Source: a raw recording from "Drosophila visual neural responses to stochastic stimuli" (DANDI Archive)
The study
The authors alter ion channel expression in single cell types of the fruit fly motion-detection circuit and ask how the timing of excitatory and inhibitory inputs relates to the speed tuning of the direction-selective T4 (light edges) and T5 (dark edges) cells. Mi4 is one of the inhibitory inputs to T4.

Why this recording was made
It is one of many from flies of different genotypes, including driver-only controls, and was not chosen for what it shows. This is a living female with RNAi against the calcium channel cacophony in Mi4. Two-photon imaging (930 nm) of the optic lobe; T4 and T5 carry GCaMP6f, brighter when calcium rises. Left: fluorescence, fixed contrast. Right: dF/F against each pixel's 25th percentile in the clip, -52.7% (black) to +460.9% (white), dim pixels damped. The clip covers 0 to 59.69 s, the first 780 of 12762 raw frames, 4 averaged per frame (about 0.31 s), assuming 13 Hz; the series header's 3 Hz is taken as an error. Smoothed by 1 px, enlarged 2x; apparently motion-corrected before storage, so margins or jumps may appear. No bleaching correction. Scale and orientation unknown. Visual stimuli were used, but their content and times here are not stored; stripes or uniform flicker are probably stray stimulus light.

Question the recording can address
Does T4/T5 calcium signal change during the session in this genotype, and if so where and when?

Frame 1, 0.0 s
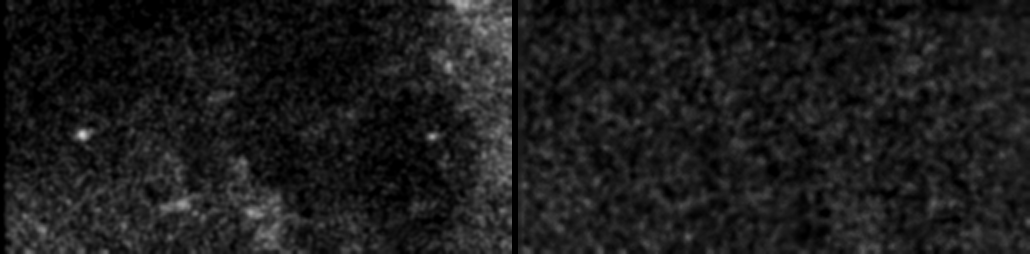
T4 and T5 are the fly's first strongly direction-selective neurons on the ON and OFF motion pathways. T4 dendrites in the medulla collect fast excitation from Mi1 and Tm3, flanked by offset inputs including GABAergic Mi4; T5 does the equivalent for dark edges in the lobula. Both send axons to the lobula plate, where, as known from other work, four layers each carry one preferred direction. A T4 cell responds when excitation arrives ahead of Mi4's delayed inhibition, so the timing of the two helps set which speeds it prefers. Here RNAi targets cacophony, the channel that admits calcium at presynaptic terminals, so Mi4 probably releases less GABA, or releases it with altered timing. T5, which lacks major Mi4 input, should be less directly affected.

At the start, the T4/T5 population appears quiet. Resting GCaMP6f is faint, concentrated in a band of probable neuropil along one edge and in patches on the opposite side of a dark gap, with two compact bright spots that may be neurites or boutons. The dF/F map holds only fine grain, with no coherent cluster above baseline, and the close-up likewise shows noise. Which layer is which, and whether a stimulus is on, cannot be told.

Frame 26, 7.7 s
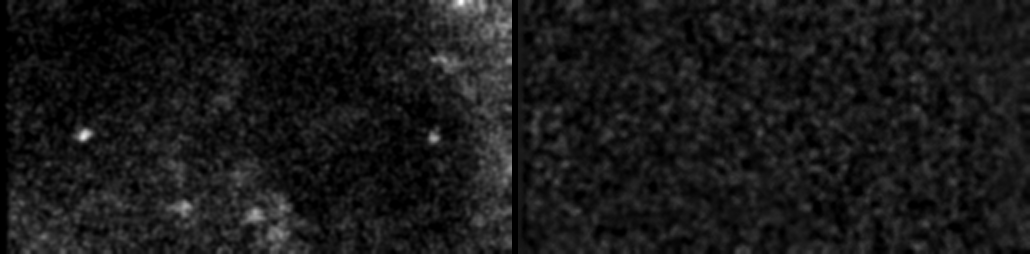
The T4/T5 population stays quiet through these first seconds: neither the neuropil band nor the patches across the gap show a sustained calcium rise, and dF/F has returned to fine grain. The one apparent signal, near 2.5 s, coincides with a small sideways displacement of the spots and patches together. A bright neurite or bouton sliding onto dimmer pixels would produce that dF/F spot, so I read it as brain movement or its correction, not a response.

The two compact spots persist with little change, which suits stable, strongly labelled or calcium-rich processes better than intermittently firing terminals.

If the RNAi has weakened Mi4's GABA release, that has not produced obvious runaway activity in T4. This is plausible, because losing inhibition alone need not drive a cell that still depends on Mi1 and Tm3 excitation. With stimulus timing unknown, however, the quiet may only mean that no effective moving edge was present.

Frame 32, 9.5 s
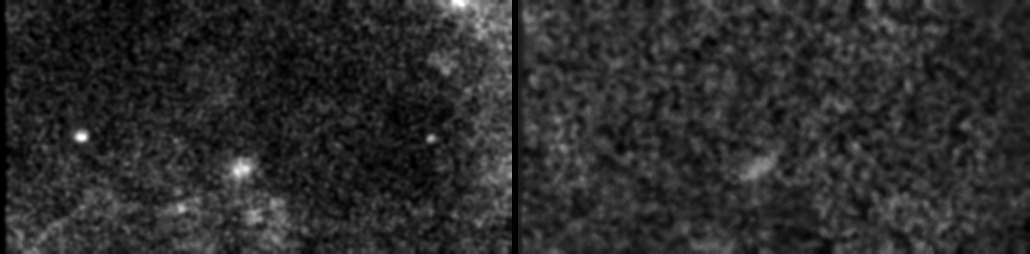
A small group of T4/T5 processes beside the neuropil patches raises its calcium, the first response of the clip. GCaMP6f is barely above background there at 8.3 s, emerges by 8.6 s and by 9.5 s reaches about three times its resting level even after the brightening background is subtracted, with a matching elongated dF/F cluster. A sub-second climb suits calcium entering through voltage-gated channels as terminals or dendrites depolarise, and only this site clearly lights up, as expected if a few columns were driven.

Light rises across the whole field, including the dark gap, from about 8.3 s, just as this site comes on. It is probably stray stimulus light rather than calcium, so a visual change may be what drives these cells. Movement explains the signal less well: both compact spots keep their place and brightness, and the neighbouring patches hold steady. A thin oblique neurite also becomes clearer nearby, from activity of its own or from slight refocusing.

A brightening scene would favour T4, but T5 cannot be excluded, and nothing here can be attributed to weakened Mi4 inhibition.

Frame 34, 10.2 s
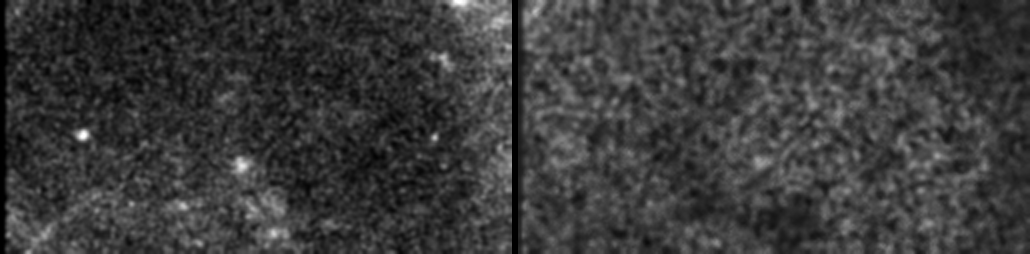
The T4/T5 processes that brightened near 9.5 s are still active, although the dF/F map makes them seem to switch off. Once the rising background is subtracted, the brightest part of the focus keeps over four-fifths of its peak at 10.2 s, and the site as a whole well over half of its gain. The dF/F cluster appears to shrink mainly because added light lifts everything around it. Calcium is therefore probably still entering these terminals or dendrites, or has only begun to be pumped out.

The site stays where it was throughout, and both compact spots barely move and keep their brightness, so tissue sliding through the plane is a weaker explanation than at first glance. A small focus change could still contribute.

The light climbs most steeply in this interval, and it does so over the whole field, so it is probably stray stimulus light and not population-wide calcium. While it changes, only this site and, more weakly, a few processes at the edge of the patches gain signal. No activity spreads through the neuropil, so there is still no sign of widespread T4 release from Mi4 inhibition.

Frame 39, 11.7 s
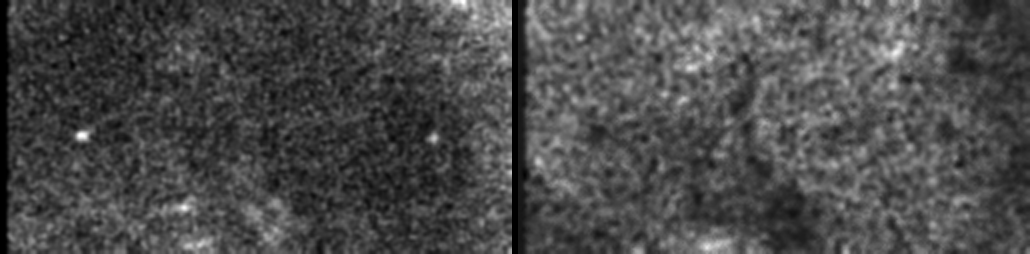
Activity passes from one small group of T4/T5 processes to another. The focus beside the neuropil patches falls to about half by 10.5 s, is barely detectable by 10.8 s and is gone by 11.1 s, a pace that calcium clearance and GCaMP6f can follow. Meanwhile processes at the edge of this neuropil, which had begun to gain weakly by 9.5 s, strengthen from 10.5 s and reach about four times their resting signal by 11.7 s, with a dF/F cluster to match. Two sites active in turn would fit an edge leaving some columns and entering others.

Neuropil movement does not explain this well: both compact spots stay in place, the patches between the two sites brighten slightly at most and the main cluster dims by only about a tenth. A new group of processes entering the plane remains possible.

Far across the gap, a faint, broad dF/F patch at 11.7 s rises just above its noise and may be a first weak response there. Light is still climbing over the whole field, so the visual scene is probably still changing. Activity stays local, without widespread T4 disinhibition.

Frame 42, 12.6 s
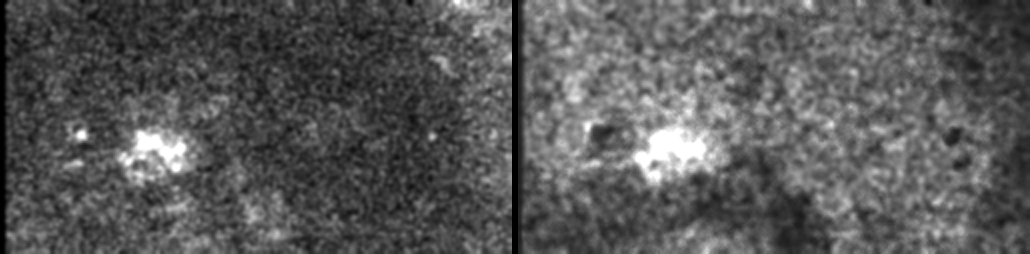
T4/T5 processes between the steadier compact spot and the neuropil patches now show the clip's strongest calcium rise so far. Activation advances stepwise: faint signal far across the gap at 11.7 s gives way to a cluster nearer by at 12.0–12.3 s, and by 12.6 s to an intense, clumped focus closer still to the neuropil patches, about seven times its resting signal and at the dF/F ceiling in part. The earlier sites fade as the new one lights up, as expected if an edge crossed the visual field and recruited neighbouring columns in turn. The clumps are probably groups of terminals or dendrites.

Light has been rising over the whole field since about 8.3 s and is nearing its maximum, so this sequence falls within what is probably one visual change. A scene growing brighter would favour T4, though the stimulus itself is unknown.

The compact spots barely move and keep nearly their usual brightness, and the patches do not disappear, so neither drift nor a shared focus shift accounts for so large a gain.

The response is strong but local, and weakened Mi4 inhibition cannot be inferred from it.

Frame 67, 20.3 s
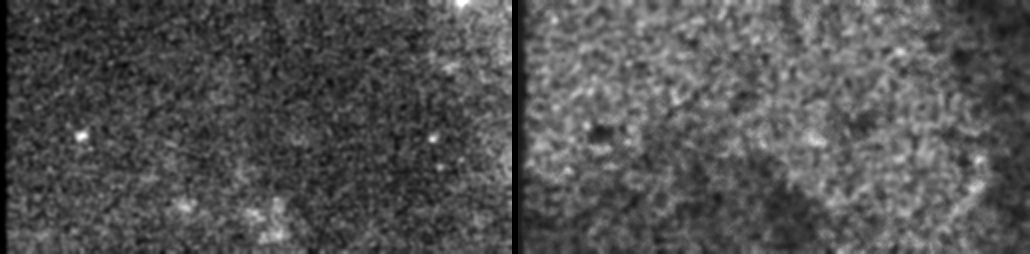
The T4/T5 processes that responded so strongly at 12.6 s switch off, and the population is then quiet until the end of the interval. Their signal falls by half within about 0.6 s and to under a fifth by 13.8 s, then leaves a faint tail that reaches rest only near 16 s. A fast fall with a slow remainder suits calcium being pumped and buffered away after depolarisation ends, better than a bright object leaving the plane at once.

Both compact spots and the neighbouring patches stay in place, so the plane is kept. The processes at the edge of the neuropil, active from 10.5 s, also decline to rest by about 14.8 s.

The added light stops climbing near 13 s and then holds steady to the end of the interval. The cells therefore fall silent once the light stops changing and stay so under steady light, as expected of motion detectors, which respond to moving edges and little to constant brightness.

The response ends without reverberating or spreading. Loss of excitation alone could end it, so this says little about Mi4.

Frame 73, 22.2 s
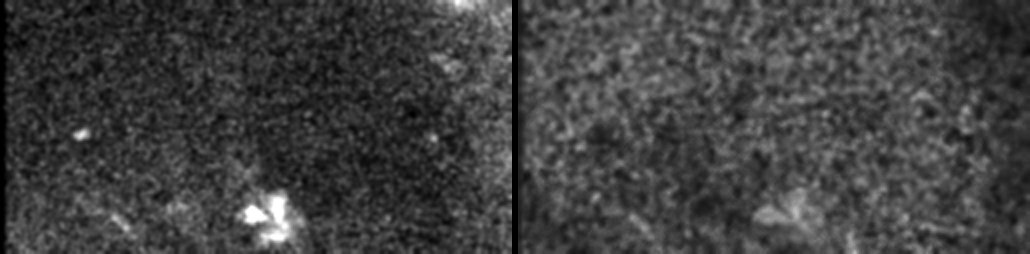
The neuropil cluster of T4/T5 processes brightens in place, most simply because its calcium rises. Its lobes hold steady until about 21.2 s, then climb within roughly 0.6 s to nearly three times their resting signal above background, and remain there at 22.2 s. Keeping the same arrangement fits calcium entering depolarised terminals or dendrites, and GCaMP6f can report a rise this fast.

The light that had been steady begins to fall at about 21 s, just before the cluster responds, so the quiet ends when the visual scene probably changes again. A darkening scene would favour T5, though both cell types carry the indicator.

A focus shift explains this less well: the adjacent patch keeps its brightness and the steadier compact spot is unchanged, while the other dims only within its usual flicker. A thin oblique neurite emerges from 21.5 s together with the cluster, and may be an axon or dendrite active at the same time.

The cluster's dF/F gain looks modest because it is bright at rest and because fading stray light lowers the whole map. Other neuropil is not recruited, so nothing points to widespread T4 disinhibition.

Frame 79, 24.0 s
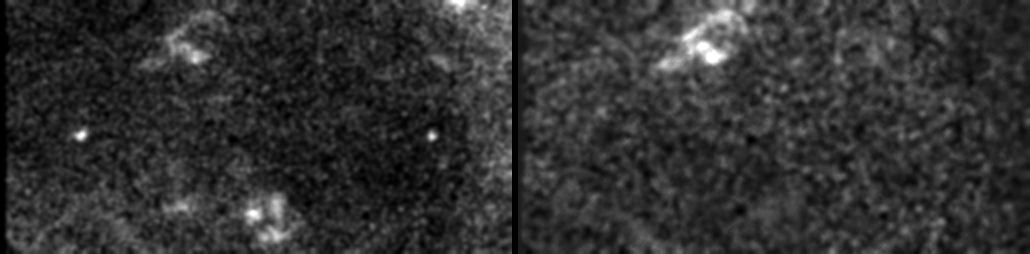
A separate group of T4/T5 processes, far across the gap from the neuropil patches, shows a steep calcium rise. Nothing stands out there at 23.4 s. By 23.7 s a focus appears at the edge of the imaged area, and by 24.0 s the strongest dF/F lies deeper in the field, in two clumps joined to thinner arms. Calcium entering depolarised terminals and their neurites could look like this, and the inward advance, like that at 12.6 s, would fit neighbouring columns being driven in turn. Both compact spots and the patches stay in place, arguing against a whole-field shift, though one bright process moving locally would look similar.

The 22.2 s response of the neuropil cluster meanwhile declines without ending. It keeps about a third of its gain at 23.1 s and a quarter at 23.7 s, then starts to climb again by 24.0 s. The thin oblique neurite declines more slowly and is gone only by 24.0 s.

The whole-field light is still falling, so the visual change is probably still in progress. Activity remains local, giving no sign of widespread T4 disinhibition.

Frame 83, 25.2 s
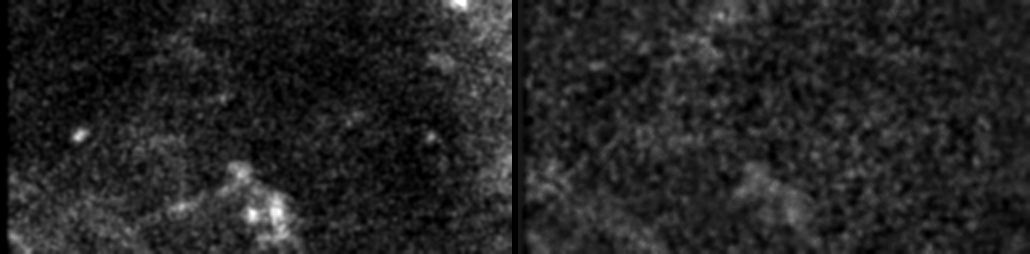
T4/T5 processes are activated briefly at several sites in turn, the broadest activity so far. The focus seen at 24.0 s weakens by 24.3 s and is barely visible by 24.6 s, as a second group lights up across the field near the compact spot beside the neuropil band. That group fades by 24.9 s, when small bouton-like foci appear near the other compact spot, where the strong response of 12.6 s arose. By 25.2 s these are fading and processes beside the neuropil patches, the site that responded at 9.5 s, are active instead. Apart from the group near the band, the sites lead progressively toward the neuropil patches, as an edge sweeping across columns might cause.

The neuropil cluster responds a second time, peaking at 24.6 s near its earlier maximum and declining by 25.2 s. A second thin neurite, distinct from the one seen at 22.2 s, is visible at 24.3–24.9 s.

Both spots stay nearly in place. Foci losing half their signal within a frame or two are plausible for calcium, since the similarly fast sensor jGCaMP7f halves in about 0.28 s in fly L2 neurons (PMC10060165). Whole-field light is still falling. Brief, separate responses still do not suggest sustained T4 disinhibition.

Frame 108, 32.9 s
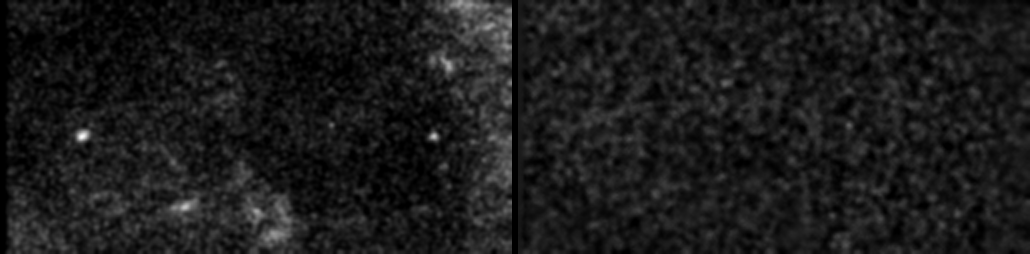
The T4/T5 population gives two last, weaker responses and then rests for about five seconds. At 25.5 s the processes far across the gap, strongest at 24.0 s, light up again at about half that strength, and they fade by 26.8 s. The group near the compact spot beside the neuropil band follows, peaking near 26.2 s at well under half its first response and fading slowly until about 28.5 s. Both sites are thus driven twice in the same order, roughly 1.5 s apart, as if a second, weaker feature of the stimulus crossed the same columns, or as if the cells responded to it with two bursts of calcium entry.

The neuropil cluster returns to rest by 26.2 s. A faint dF/F band in the neuropil beyond it fades until about 27.7 s, a slow decline that would suit calcium being cleared.

The whole-field light reaches its low level by about 27.5 s and stays there, and the cells remain quiet under it. Both compact spots stay in place, so the plane is kept and the cells probably lack effective drive. Mi4 knockdown has left no visible sustained activity.

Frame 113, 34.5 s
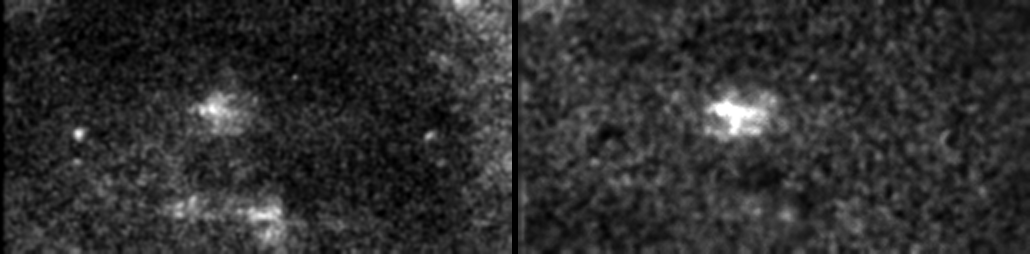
A compact group of T4/T5 processes, in tissue that was dim at rest, shows a steep calcium rise and ends the quiet period. Weak signal appears first at 33.5–33.8 s nearer the compact spot on the patch side, where the strong response of 12.6 s arose, now at about a fifth of that strength. Thin, line-like processes appear around it, and by 34.2 s, as it declines, a diffuse glow lies beyond the first site. Within the next 0.3 s this becomes an intense, branched focus. The order would fit an edge driving neighbouring columns in turn, this time leading away from the neuropil patches rather than toward them.

The neuropil is recruited too: the patch beside the cluster brightens by about half at 34.2–34.5 s and the cluster itself gains strongly by 34.5 s. Activity is therefore not confined to one site.

Both compact spots shift slightly together, far less than the distance between active sites, so drift cannot explain the focus. Whole-field light begins rising again at about 33.2 s, just before the first signal, so the cells are probably answering a new visual change. That does not reveal Mi4's contribution.

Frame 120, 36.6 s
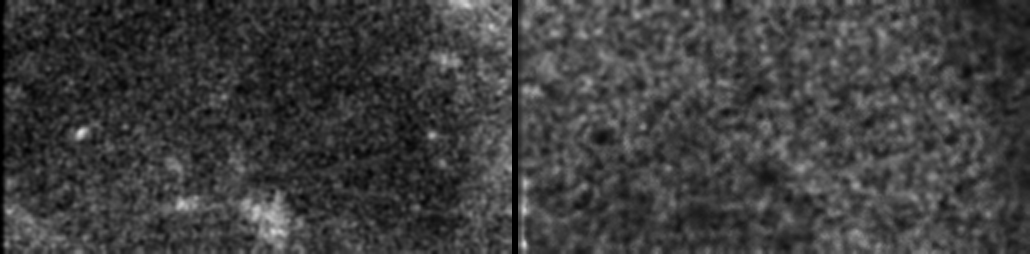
The T4/T5 response moves on to neighbouring processes and then ends. The branched focus dims slightly at 34.8 s while a parallel band lights up beyond it, away from the neuropil patches. By 35.1 s the first site is only a trace, and an intense oblique chain of clumps occupies the second site and extends outward, its far end peaking last at about 35.4 s. Both sites being active at 34.8 s fits successive calcium entry into adjacent columns better than one bright process sliding, as an edge crossing the visual field might cause. The compact spots barely move.

Only a remnant survives at 35.7 s, and none is clear by 36.0 s. Losing about half the signal per frame is fast but within what GCaMP6f can follow once calcium entry stops.

The neuropil cluster stays active alongside, peaking near 35.1 s at nearly twice its rest level, subsiding until 36.3 s and starting to climb again at 36.6 s. It looks diffuse, but it is never at rest here.

The whole-field light climbs slowly and then faster after 36.3 s, probably stray stimulus light. Brief, self-ending activity shows no sustained disinhibition, but cannot test Mi4's effect on timing.

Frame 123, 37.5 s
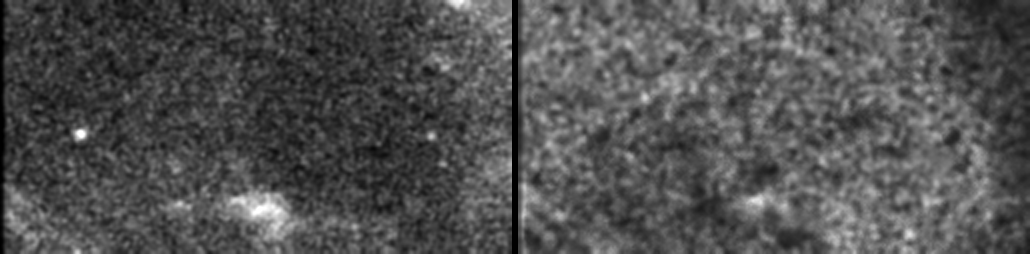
The neuropil cluster of T4/T5 processes responds again, and this gain is most simply a rise in calcium. Above the background it climbs from 36.3 s to more than twice its resting level by 37.5 s, its centre first and then the lobe toward the adjacent patch. Only that lobe stands out in dF/F, because the whole-field light is rising fast at the same time and masks the rest. The adjacent patch, which had brightened at 36.6 s, falls back toward rest, and both compact spots keep their brightness, so a shared focus shift would not explain the cluster's gain, though a small local one could add to it.

The light climbs most steeply between 36.3 and 37.8 s, so the cluster becomes active while the visual scene is probably changing.

The broad rise in grain leaves the compact spots and much of the cluster relatively dark in dF/F. Light added evenly would do this, since it is a smaller fraction of a bright baseline, so this supports stray light over population-wide calcium entry.

The sites active at 34.5–35.1 s stay silent, so there is no rebound or sustained disinhibition.

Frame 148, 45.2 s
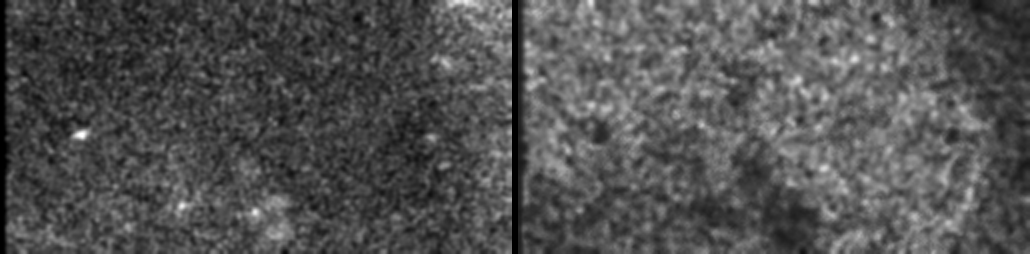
The T4/T5 population returns to rest and stays there for about five seconds. The neuropil cluster holds its calcium signal until 38.5 s, at about twice its resting level, then subsides over 1.5 s and reaches rest between 40.0 and 40.6 s. A few processes just beyond it show a small dF/F rise at 38–39 s and fade with it. The gradual decline, with the adjacent patch steady at its resting brightness and both compact spots in place, suits waning drive and calcium clearance better than a change of focus.

From then to 45.2 s the cluster keeps only its faint lobes. A thin dF/F line at 44.0 s, barely above the grain and gone by 45.2 s, is too weak to call a neurite's response.

The whole-field light reaches its maximum at about 38 s and holds there. The cells therefore go quiet under steady bright light, as they did at 14–21 s, which is what direction-selective cells should do if constant brightness offers no moving edge. The cluster region and spots stay dark in dF/F, again favouring stray light over population-wide calcium entry.

Mi4 knockdown still shows no sustained disinhibition.

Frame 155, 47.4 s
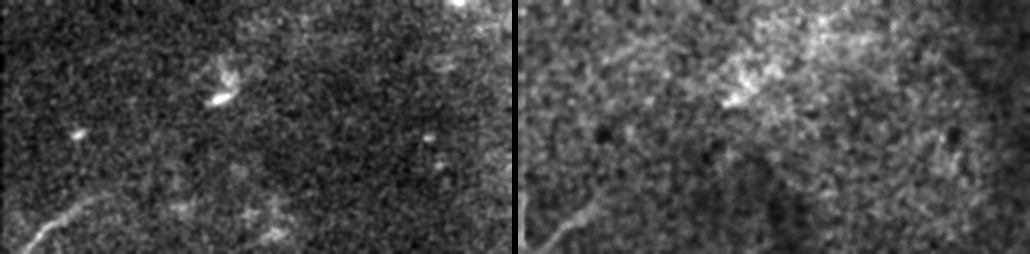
T4/T5 processes in the tissue that was dim at rest produce another brief, strong calcium rise, ending about five to six seconds without a clear response. Signal appears beside the neuropil cluster at 46.2 s and strengthens at 46.5 s, and a diffuse site lies farther out by 46.8 s. An intense two-lobed focus ignites beyond that within the next 0.3 s, at the very site that fired at 34.5–35.1 s and about as strongly, with dF/F at the display ceiling. By 47.4 s it has lost roughly half its signal, and a weaker, diffuse dF/F band extends still farther from the cluster. This outward order would suit an edge driving neighbouring columns in turn.

A long, curved neurite also brightens, from 45.8 s to a peak at 46.8 s, one frame before the focus, and has lost more than half of that gain by 47.4 s. Its timing would suit a brief calcium rise in a neurite, though refocusing is possible. The compact spots hold position.

The whole-field light begins to fall at about 45.5 s, after holding steady, so a visual change probably evokes this response too. It stays local and short, giving no sign of sustained T4 disinhibition.

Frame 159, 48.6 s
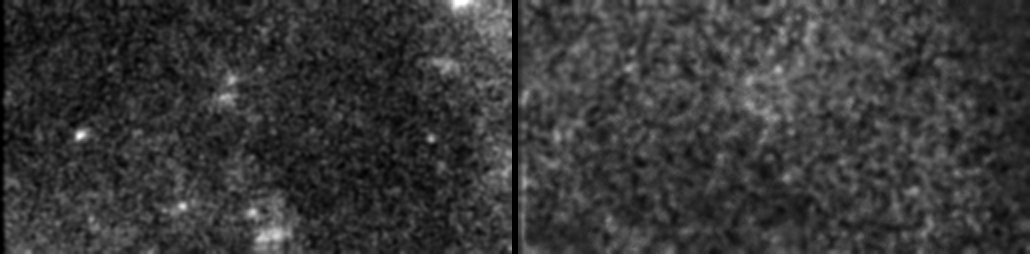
The T4/T5 response moves outward once more and then dies down. As the two-lobed focus fades by 47.7 s, the weak dF/F band concentrates in processes farther from the neuropil cluster, at the edge of the imaged area. These peak at 47.7 s and keep less than half of that by 48.0 s. This continues the outward order seen from 46.2 s and would fit an edge leaving one group of columns for the next, with calcium cleared once the drive passes. The end of the sequence may lie outside the field.

The two lobes of the former focus brighten weakly again at 48.3–48.6 s, to about a quarter of their 47.1 s gain. Their dF/F is faint, but they are now clearly above their resting signal, so some calcium has probably entered again. The neuropil cluster also begins to rise by 48.6 s.

The curved neurite continues its decline, is barely traceable at 48.0 s and then disappears, while both compact spots hold position.

The whole-field light falls throughout, so the probable visual change is still going on. The renewed signal is small and local, so sustained T4 disinhibition is still not evident.

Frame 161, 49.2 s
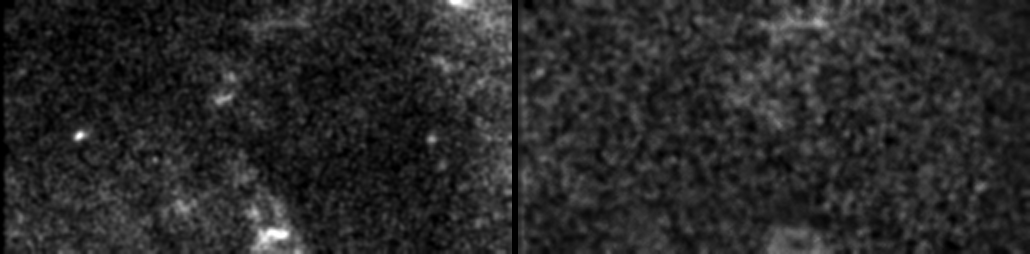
The neuropil cluster of T4/T5 processes responds again, with a moderate rise in calcium. Its main lobe brightens by 48.9 s and again by 49.2 s, reaching a little over one and a half times its resting signal, and a small, fairly even dF/F patch covers it. The whole-field light is falling steeply at this time, so added light cannot explain the gain. Calcium entering several depolarised terminals or dendrites could. The adjacent patch keeps its resting brightness and both compact spots hold position, so a focus change is not needed, though a small one could add to it. The cluster is the last site to become active in this sequence, as it was after the outward advance of 34.5–35.4 s.

Far across the formerly dim tissue, near the edge of the imaged area, a thin process shows a faint dF/F streak by 49.2 s, probably a weak second response where signal peaked at 47.7 s. The two lobes of the 47.1 s focus also stay modestly above rest. These small, patchy signals, present while the light still changes, do not amount to widespread T4 disinhibition.

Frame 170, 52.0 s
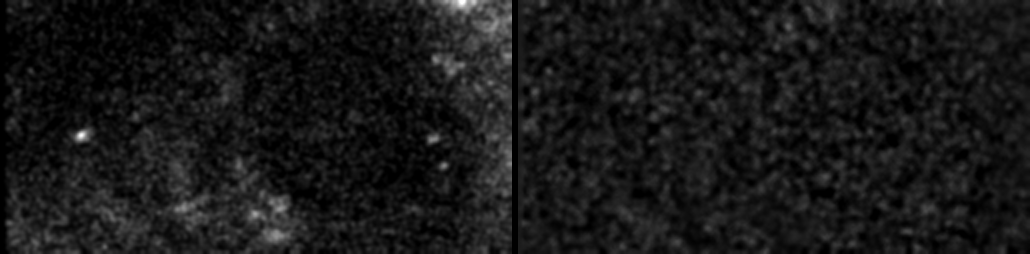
T4/T5 activity subsides to rest after weak signals that never grow into another strong response. The neuropil cluster loses its dF/F patch by 49.8 s and settles into separate lobes near their resting brightness, within about 0.6 s of its peak. The adjacent patch does not change with it, so falling calcium explains this at least as well as a change of focus.

The thin process far across the formerly dim tissue fades by 49.8 s, reappears more diffusely at 50.2–50.5 s and is nearly gone by 51.1 s. Weak repeated drive to a few cells could do this, as could a neurite moving through the plane. The lobes at the 47.1 s response site stay modestly above rest until about 50.5 s, merge and dim, and are lost by about 51.7 s.

The whole-field light falls to its low level by about 51.4 s, and the last local signals end with it. Their timing suggests that the cells were being driven weakly until the visual change was over. Both compact spots hold position, and no sustained disinhibition appears.

